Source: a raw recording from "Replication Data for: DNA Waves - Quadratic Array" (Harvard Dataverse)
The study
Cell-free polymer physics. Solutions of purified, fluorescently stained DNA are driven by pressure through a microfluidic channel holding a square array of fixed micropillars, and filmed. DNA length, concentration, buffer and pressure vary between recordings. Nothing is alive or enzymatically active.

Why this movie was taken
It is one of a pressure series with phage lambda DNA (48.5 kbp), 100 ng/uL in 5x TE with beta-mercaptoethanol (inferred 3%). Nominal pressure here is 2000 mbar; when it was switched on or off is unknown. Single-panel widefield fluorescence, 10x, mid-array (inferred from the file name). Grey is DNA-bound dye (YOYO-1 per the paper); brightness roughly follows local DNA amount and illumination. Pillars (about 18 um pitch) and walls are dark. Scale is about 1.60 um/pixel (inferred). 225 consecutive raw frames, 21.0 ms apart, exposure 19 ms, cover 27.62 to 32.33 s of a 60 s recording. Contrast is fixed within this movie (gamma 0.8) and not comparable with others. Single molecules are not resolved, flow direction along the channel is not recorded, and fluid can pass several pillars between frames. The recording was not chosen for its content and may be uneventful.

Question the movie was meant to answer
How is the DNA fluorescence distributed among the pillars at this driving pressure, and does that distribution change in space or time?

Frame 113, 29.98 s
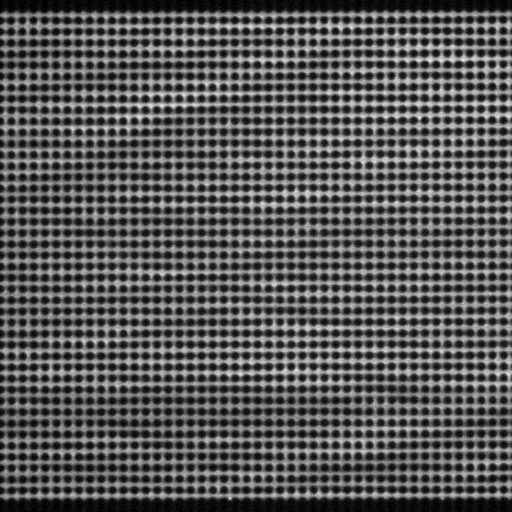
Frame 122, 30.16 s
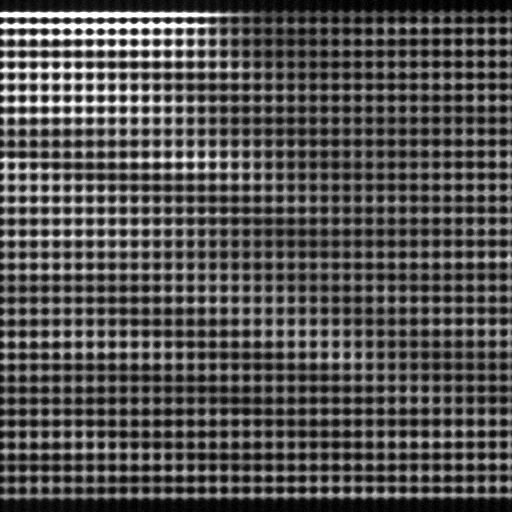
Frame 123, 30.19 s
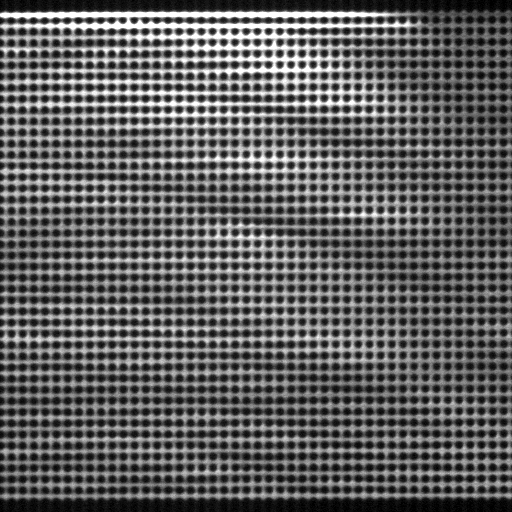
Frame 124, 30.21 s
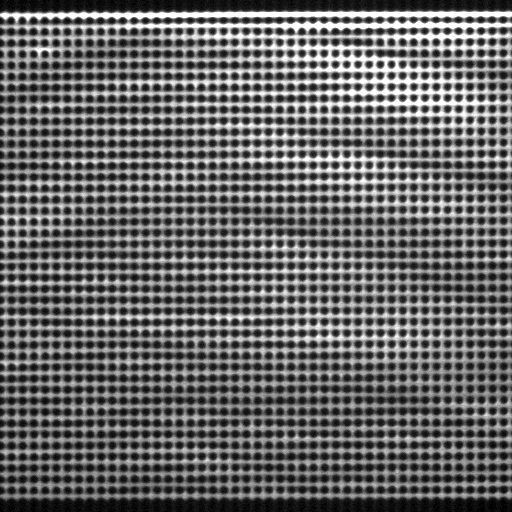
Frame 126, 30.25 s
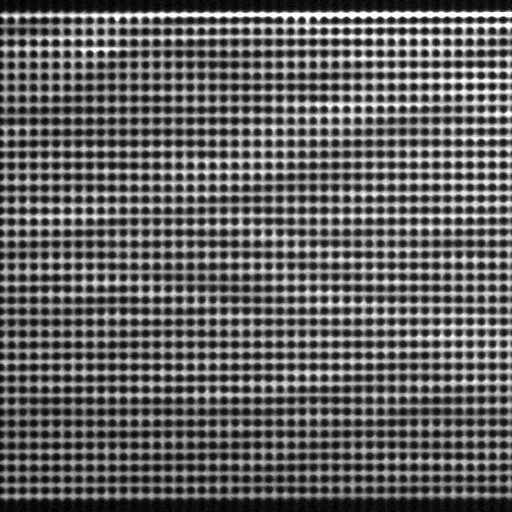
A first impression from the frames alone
An array-wide drop in DNA, with streaks smoothed out, precedes the largest front. Frames: the signal falls by about 13% over nearly the whole field, and the wall lane drops to little over half its usual level before rich solution enters at 30.14 s. At 30.16 s the close-up ahead of the front is dim and unusually even, lacking the usual flickering lane streaks. The depletion spreads over about 0.8 mm of array in roughly 0.1 s, faster than most of the 1-6 mm/s bands. Inference: a precursor may run near fluid speed, either because chains are held back upstream while poorer solution runs on, or because the throughput briefly changes. Loss of streaks would fit solution too dilute or too slow to sustain elastic fluctuations. A poorly mixed slug also fits.

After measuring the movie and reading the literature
DNA-poor stretch flows just ahead of rich front
Once in this recording, almost the whole pillar array dims by about 14% for roughly 0.15 s just before a rush of DNA-rich solution; the dim stretch crosses the view at about the same speed as the front behind it and keeps its normal fine streaks, so it looks like a poor-then-rich parcel carried by the flow, of unknown origin.

What is missing first: the cause cannot be tested here, because there is no upstream view, no pressure log and only 4.7 s of a 60 s recording. What can be described is one event.

Stained lambda DNA is driven through a pillar array at 2000 mbar. For 2.2 s the mean brightness varies by about 1%. Then the array becomes DNA-poor: the mean falls to 0.86 and finally to 0.83 of normal, and a bright front follows. In 39 of 44 lanes the level drops below anything seen in quiet frames, while 3 lanes hardly change. A second, deeper trough hugs the front, down to 0.55 in the upper lanes.

A lamp flicker does not fit, because the drop travels from left to right: in none of 400 resamples of lanes was it simultaneous. Pillars and walls dim too, but glow from neighbouring DNA would do that.

Two parts of the first reading fail. The drop crosses the view in 2.6 frames (2.1-3.5) and the front in 2.9 (2.7-3.0), so there is no sign that one outruns the other, to within about 25%. The fine streaks are not lost: relative to the lower brightness their contrast is normal to slightly high over most of the region ahead of the front, whereas half-smoothed streaks are clearly detected.

The best account is a poor and a rich parcel carried together. Hold-back of DNA upstream and later release would fit, and PMC10893274 describes accumulation and shedding of DNA at pillars. A poorly mixed feed or brief clog fits at least as well: the later excess is twice the deficit, and early-dip depth does not predict front height by lane. A modest change in flow alongside is not excluded, since the only speed gauge available does not scale with pressure.

It does not generalise. Of two large fronts in this movie one has a field-wide lead; 0 of 4 other movies has a comparable one, though 3000 mbar shows weaker dips of 3-6%. Small dips before steep rises are nearly matched by dips after steep falls.

The source paper could not be read. Waves and low-DNA zones are known from the group's later papers; only this single wide, poor lead is left as new, and it may be an accident of the feed.

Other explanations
Uneven feed, poor mixing or a transient clog upstream: fits a single event, net excess and no repeat; not excluded; about 40%, inside the advected class.
Throughput or pressure change: should dim all columns at once; 0 of 400 resamples do. The fast component is 146-182 px/frame in windows over the dip against 162-186 in 8 of 10 quiet windows (two gave about 290). This is a weak gauge of flow, because the same peak lies near 150 px at both 1500 and 3000 mbar, and the slow component shifted from 0-10 to about 15 px/frame during the dip. A modest flow change accompanying the parcel is therefore not excluded; as the main cause about 15%.
Precursor outrunning the front: no speed difference within about 25%; a small one would pass unseen; about 7%.
Every rich front has a depleted lead: 1 of 2 large fronts here; at 3000 mbar the dip before steep rises (0.936, n = 1088) is nearly matched by that after steep falls (0.944, n = 1137), so mostly selection. In favour: blocks with higher second-front peaks had slightly deeper prior minima (Spearman -0.34, p = 0.001, neighbouring blocks not independent), and steep changes above 0.2 are more often rises than falls (419 against 281; 378 against 237 at 3000 mbar).
Lamp, focus, repeated frames, display: about 2%.
Loss of elastic streaks by dilution or slowing: tested, not seen.

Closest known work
Nearest: PMC10893274 (opened). Same: DNA concentration waves in quadratic arrays, low-DNA zones in pillar gaps, cycles of accumulation and shedding, cascade shedding in a sparse array. Differs: 400 ug/mL; the passages read describe no nearly channel-wide poor stretch directly ahead of one front. That single event is all that is left as new.
PMC10603618 (opened): triangular pillars; cyclic concentration variation, depleted dead zones, mean velocities 8.7-10 mm/s, the same order as here. Differs: pillar shape and concentration; no precursor in the passages read.
PMC9611613 (opened): concentration fluctuations over about 0.5 mm at ms times in DNA sorting arrays. Differs: sample stream, no front with a lead.
Kawale et al. 'dead zone washing': cited in PMC10893274, not opened.

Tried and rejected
Streak smoothing, with a positive control: not seen. Depleted lead as a general feature, with a time-reversed control: not supported. Wall and pillar glow as lamp control: not discriminating. Main correlation peak as flow speed: dominated by a slow or standing component; its second peak does not scale with pressure, so its reading as fluid speed is inference. Dip depth against front height by lane band: early dip -0.02; trough -0.35, p = 0.28. Raw data: these are consecutive unaveraged frames, so averaging cannot make the dip; repeated frames are absent; no pixels clip in the dip. Fixed contrast and gamma cannot make a travelling dip, but the black offset makes fractional dims uncertain. The excerpt ends at 32.33 s, so rarity in the full 60 s is unknown. 116 mbar frames are paired averages, a less sensitive negative.

